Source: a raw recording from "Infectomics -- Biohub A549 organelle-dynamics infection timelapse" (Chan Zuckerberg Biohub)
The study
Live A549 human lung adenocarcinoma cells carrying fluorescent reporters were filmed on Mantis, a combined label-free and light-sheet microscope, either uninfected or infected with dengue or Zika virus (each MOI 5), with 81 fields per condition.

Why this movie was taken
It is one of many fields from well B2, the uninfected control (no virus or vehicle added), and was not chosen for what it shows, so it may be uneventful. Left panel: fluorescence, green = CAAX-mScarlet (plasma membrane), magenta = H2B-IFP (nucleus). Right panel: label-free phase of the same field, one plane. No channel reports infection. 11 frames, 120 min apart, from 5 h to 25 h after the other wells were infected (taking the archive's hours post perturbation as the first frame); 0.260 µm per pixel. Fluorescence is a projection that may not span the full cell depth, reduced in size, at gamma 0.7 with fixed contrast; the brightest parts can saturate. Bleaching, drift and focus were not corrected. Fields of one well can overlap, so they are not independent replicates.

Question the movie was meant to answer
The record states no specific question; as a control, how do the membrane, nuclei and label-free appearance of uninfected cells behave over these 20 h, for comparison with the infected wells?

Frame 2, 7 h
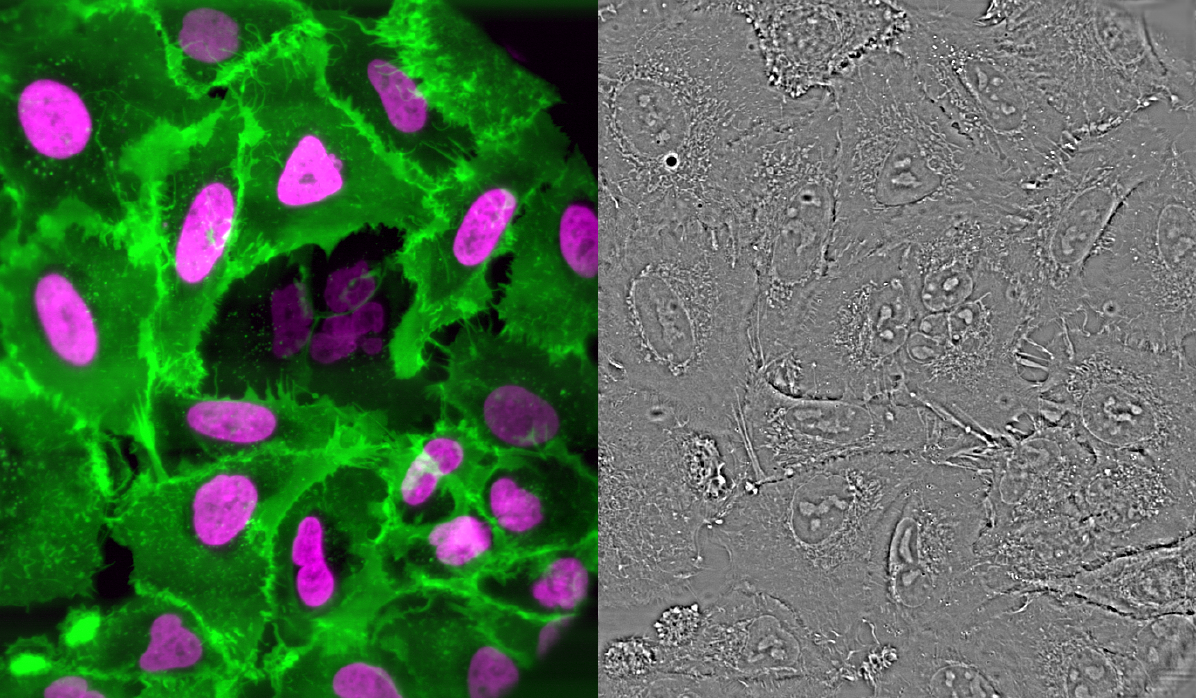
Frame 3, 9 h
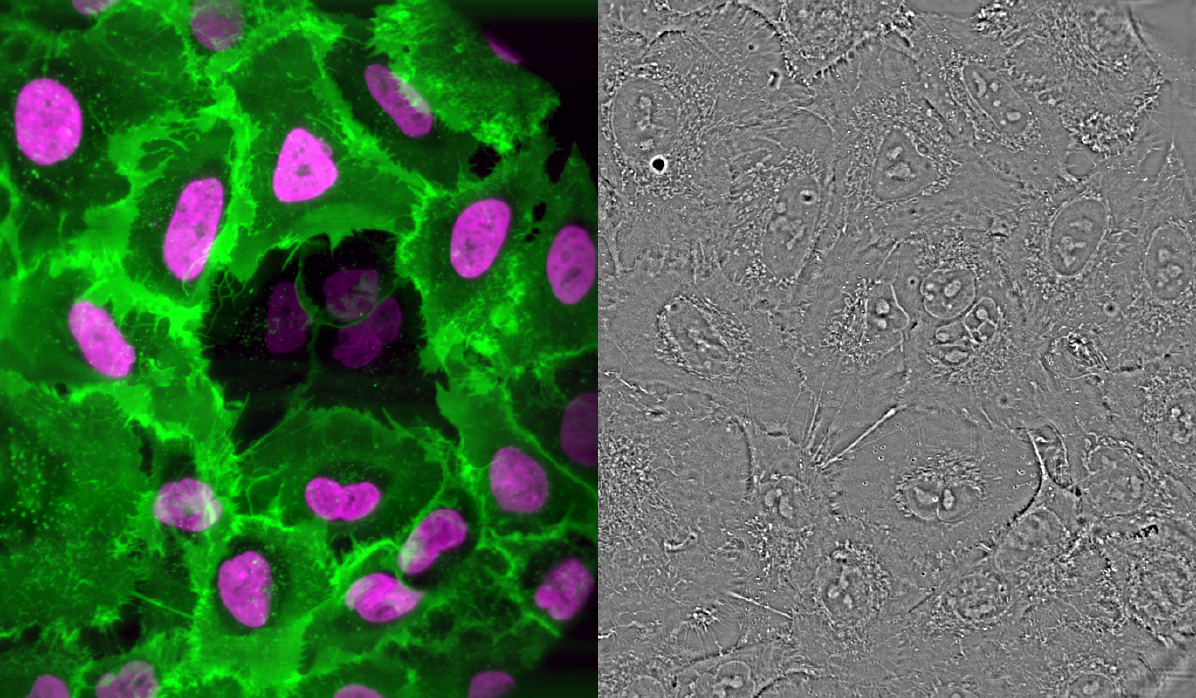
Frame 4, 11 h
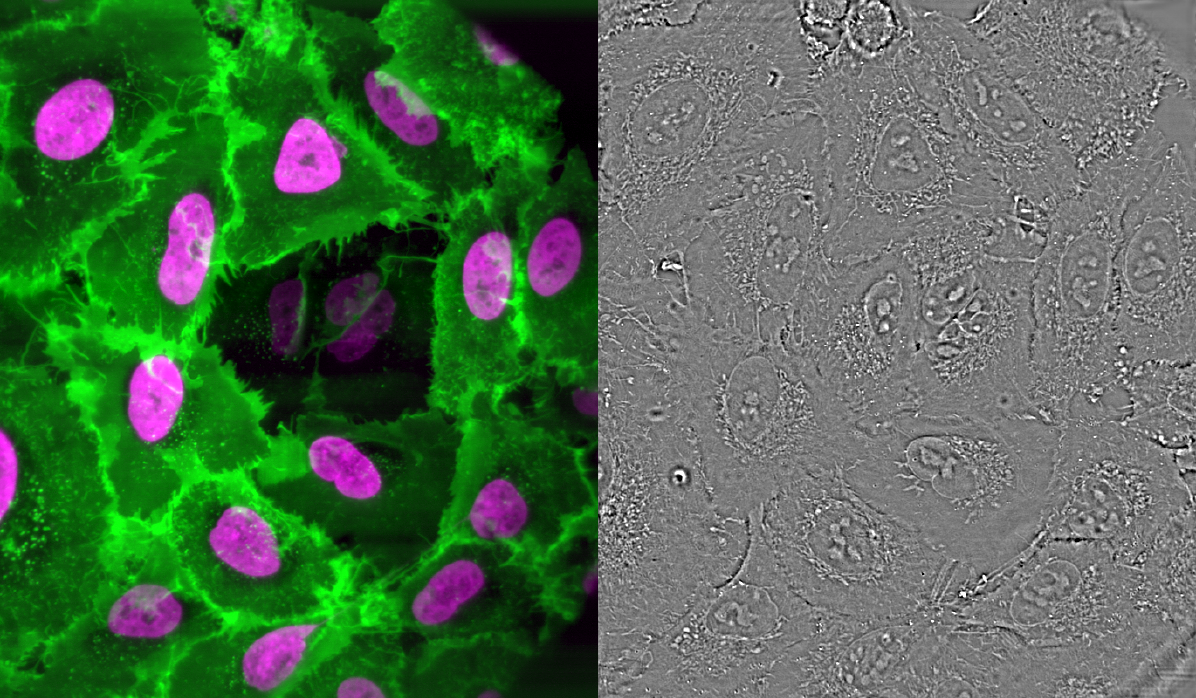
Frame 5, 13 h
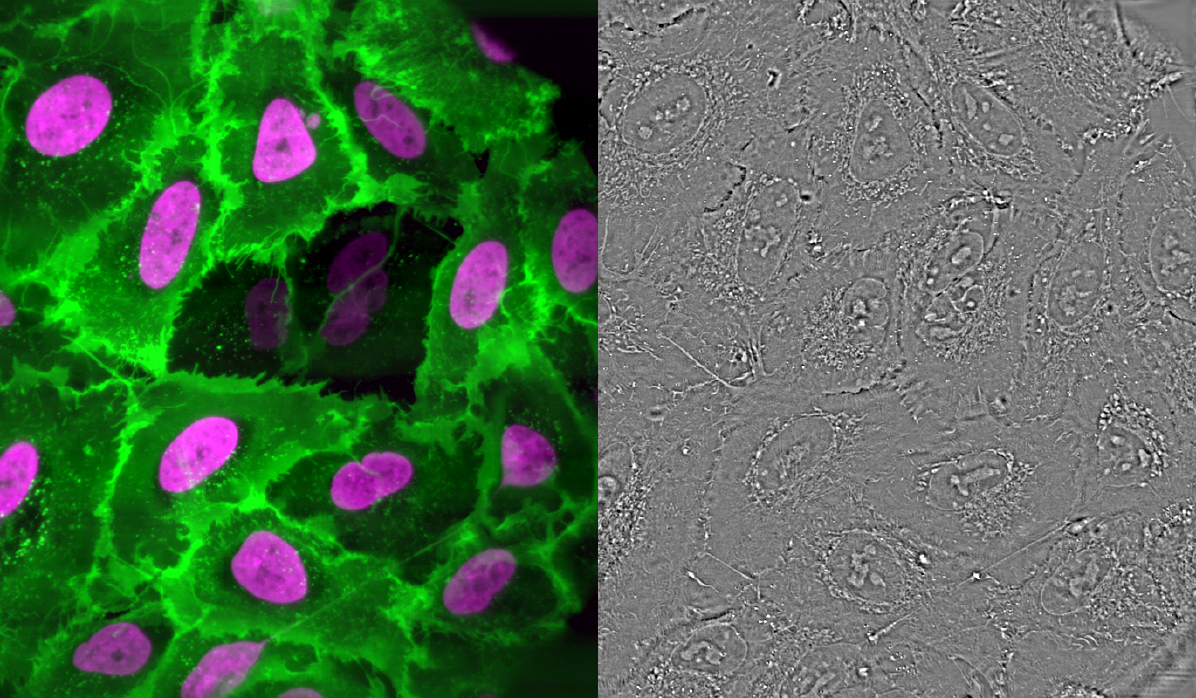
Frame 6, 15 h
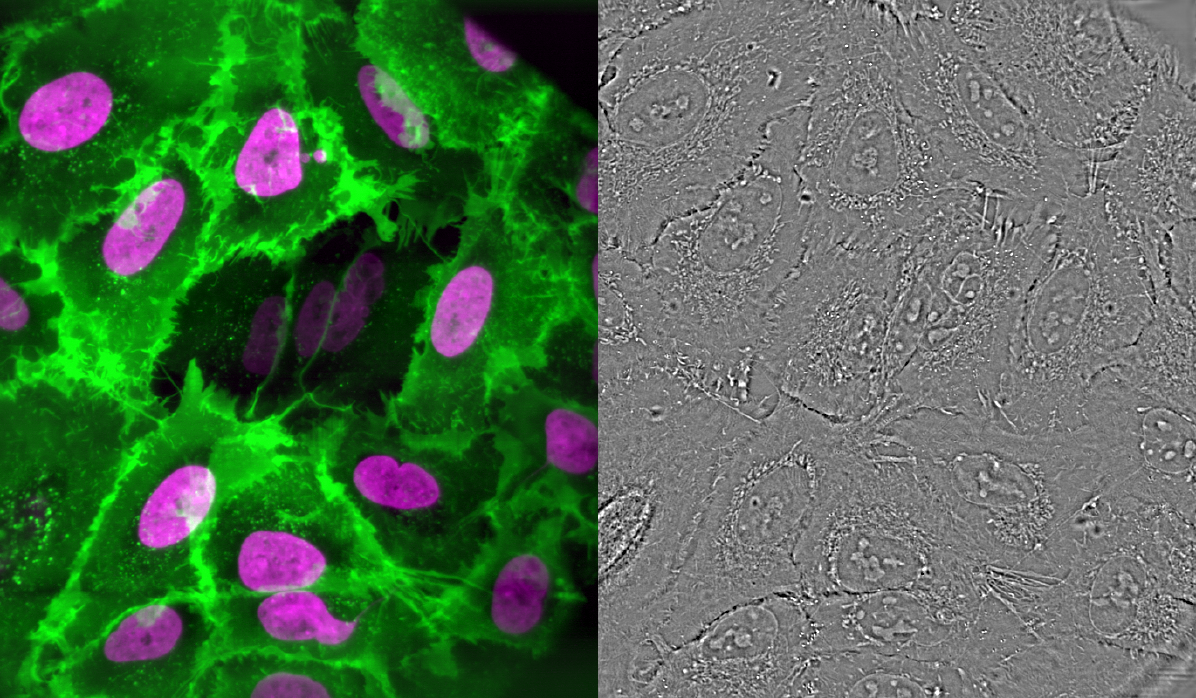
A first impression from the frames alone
Chromatin bridge stretched to about 80 µm in interphase, then lost with slow recoil of the remaining nucleus. In the frames, two nuclei appear close together at 7 h, show facing beaks at 9 h and are joined by an H2B thread at 11 h. The thread spans about 80 µm at 13 h, is faint in the middle at 15 h, bends at 17 h and is reduced to a bent tail by 21 h. The tail then shortens and curls while the nucleus becomes smoother over about 4 h. Chromatin bridges are known to persist for hours and break during migration. The less ordinary part is the slow recovery of nuclear shape and tail retraction in an unperturbed cell. The break is inferred, because the sister left the field at about 19 h.

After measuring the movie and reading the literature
Unresolved DNA bridge bends, thins and vanishes
In one pair of nuclei, probably newborn sisters, seen in 1 of 6 movies, a chromatin thread joined them for at least 8 hours (probably 12 to 14), became kinked and unevenly thin, and then disappeared from view, leaving a tail that shortened mainly as its nucleus moved toward the tip.

Chromatin bridges form when chromosomes fail to separate cleanly. This uninfected A549 field holds one, in 1 of 6 movies examined. Three tests the story needs could not be run: the sister leaves the frame, no overlapping field was found, and there is no BAF, lamin or actin marker. Breakage and its cause are therefore inferred.

At 5 h there is one large nucleus; at 7 h two smaller ones lie together, and by 9 h they have facing beaks. Mitosis fell between frames. An H2B thread joins them from 11 h: 45 µm, then 74 µm at 13 h, 64 and 67 µm at 15 and 17 h, and at least 57 µm at 19 h, where the frame cuts it. It is longest at 13 h and bends from 17 h.

It is not lost when its middle fades at 15 h. At 19 h it can still be traced to the frame edge, with a bright kinked part near the kept nucleus and a thin, straight outer part, although single bins of the thin part are near background. A CAAX line and a phase rod follow the outer part, suggesting a membrane canal. At 21 h nothing is detected beyond about 25 µm. Loss falls at 19-21 h.

'Slow recoil' is not supported. Between 21 and 25 h the tail shortens from 21-24 to 9-15 µm. The nucleus moves 14 µm rightward; the tip moves 5-6 µm, also rightward, not back toward the nucleus. Against any special mechanism, six other nuclei move 3.5-14 µm in the same time, so ordinary migration is enough. The outline becomes smoother (solidity 0.93 to 0.98), but lobing was already present at 19 h with the bridge intact, and the nucleus ends more elongated (aspect ratio 2.07), not rounder. A fast snap would be missed.

The projection could hide a continuing thread that left its depth, and H2B fails on stretched bridges. The gamma display and saturation limit intensity claims, and the 2 h sampling limits timing. None of these would create a thread that joins two beaked nuclei in five consecutive frames.

The record says nothing of it. Umbreit et al. (PMC7347108) report interphase bridges with a median life near 10 h, bends, taut and slack segments, and breakage in the taut part; PMC12528419 reports nuclear deformation under bridge tension. This is a clear single example of known behaviour and says nothing about infection. Short-interval filming with BAF, and both sisters in view, would settle the ending.

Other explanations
1) Not broken: H2B too stretched or depleted to be seen, or out of the projection (20-25%). For: H2B reports stretched bridges poorly (PMC7347108, PMC8505897); the 19 h signal is only a few times the null, with one bin near it. Against: the thin part seen at 19 h is undetected beyond 25 µm at 21 h, the phase rod is shorter, and the tail later bends.
2) Cut by nuclease or abscission rather than snapped (about 25%). For: total length falls after 13 h and the thread bends. Against: the outer segment is straight and thin at 19 h, so tension may be local. Needs BAF, actin or TREX1 readouts.
3) CAAX bleed-through from a retraction fibre (<2%). Against: bright thread segments lack CAAX excess (red 17, green -36 at 17 h), and other CAAX fibres give no red thread.
4) Overlap of unrelated nuclei, or a nuclear tail from migration without a sister (<3%). Against: continuous thread and beaks at both ends.
5) Bridge caused by imaging or the reporter: untested. SiR-DNA, a dye not used here, does this (PMC10509460, abstract only).

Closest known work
Nearest: PMC7347108 (Umbreit 2020; passages opened). Same: bridges persist in interphase (median lifetime about 10 h), lengthen as cells migrate, show acute bends and taut/slack segments, the slack part retracting and breakage in the taut part (23 of 25); stubs remain; less motile lines rarely exceed 100 µm. Differs: induced bridges, GFP-BAF, other cell lines; no nucleus-versus-tip movement in the passages read.
PMC12528419 (passages opened). Same: nuclei with bridges deformed by tension; stretched and loose bridges; shape differs when broken. Differs: cytokinesis, not late interphase, and other cell lines.
PMC8505897 (passages opened). Bridges can last into interphase; H2B versus BAF caveat; end retraction in mitosis.
Maciejowski 2015: not opened, cited through PMC7347108. PMC10131833, PMC12940321, PMC10509460: abstracts or openings only.
Left as new: a spontaneous example in A549 with a membrane marker, and the tail geometry in one cell.

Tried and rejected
Loss at 15-17 h through the faint middle: rejected, the thread is traceable at 17 and 19 h. Slow elastic recoil: not supported as worded. My first figure of about 3 µm for tip movement used hand-placed ends; fixed thresholds give 5-6 µm net (up to about 7-8 µm in the first 2 h), so 'nearly stationary' was withdrawn. One slow neighbour (3.5 µm) was a poor drift reference: the median nucleus moved 10.6 µm; phase registration gives 0-1 px but may lock on fixed pattern. Subtracting the median nuclear motion (+5.6, +5.0 µm) changes the tip's move to about 9 µm, mostly upward, and the nucleus' to about 11 µm; the fixed-tip reading depends on the reference frame. Minimal-cost continuation test at 21 h: uninformative. Kept nucleus at 15 h merged with a neighbour and was discarded. Unequal H2B between sisters not interpreted (uneven light, saturation). Searches found no A549-specific bridge report.

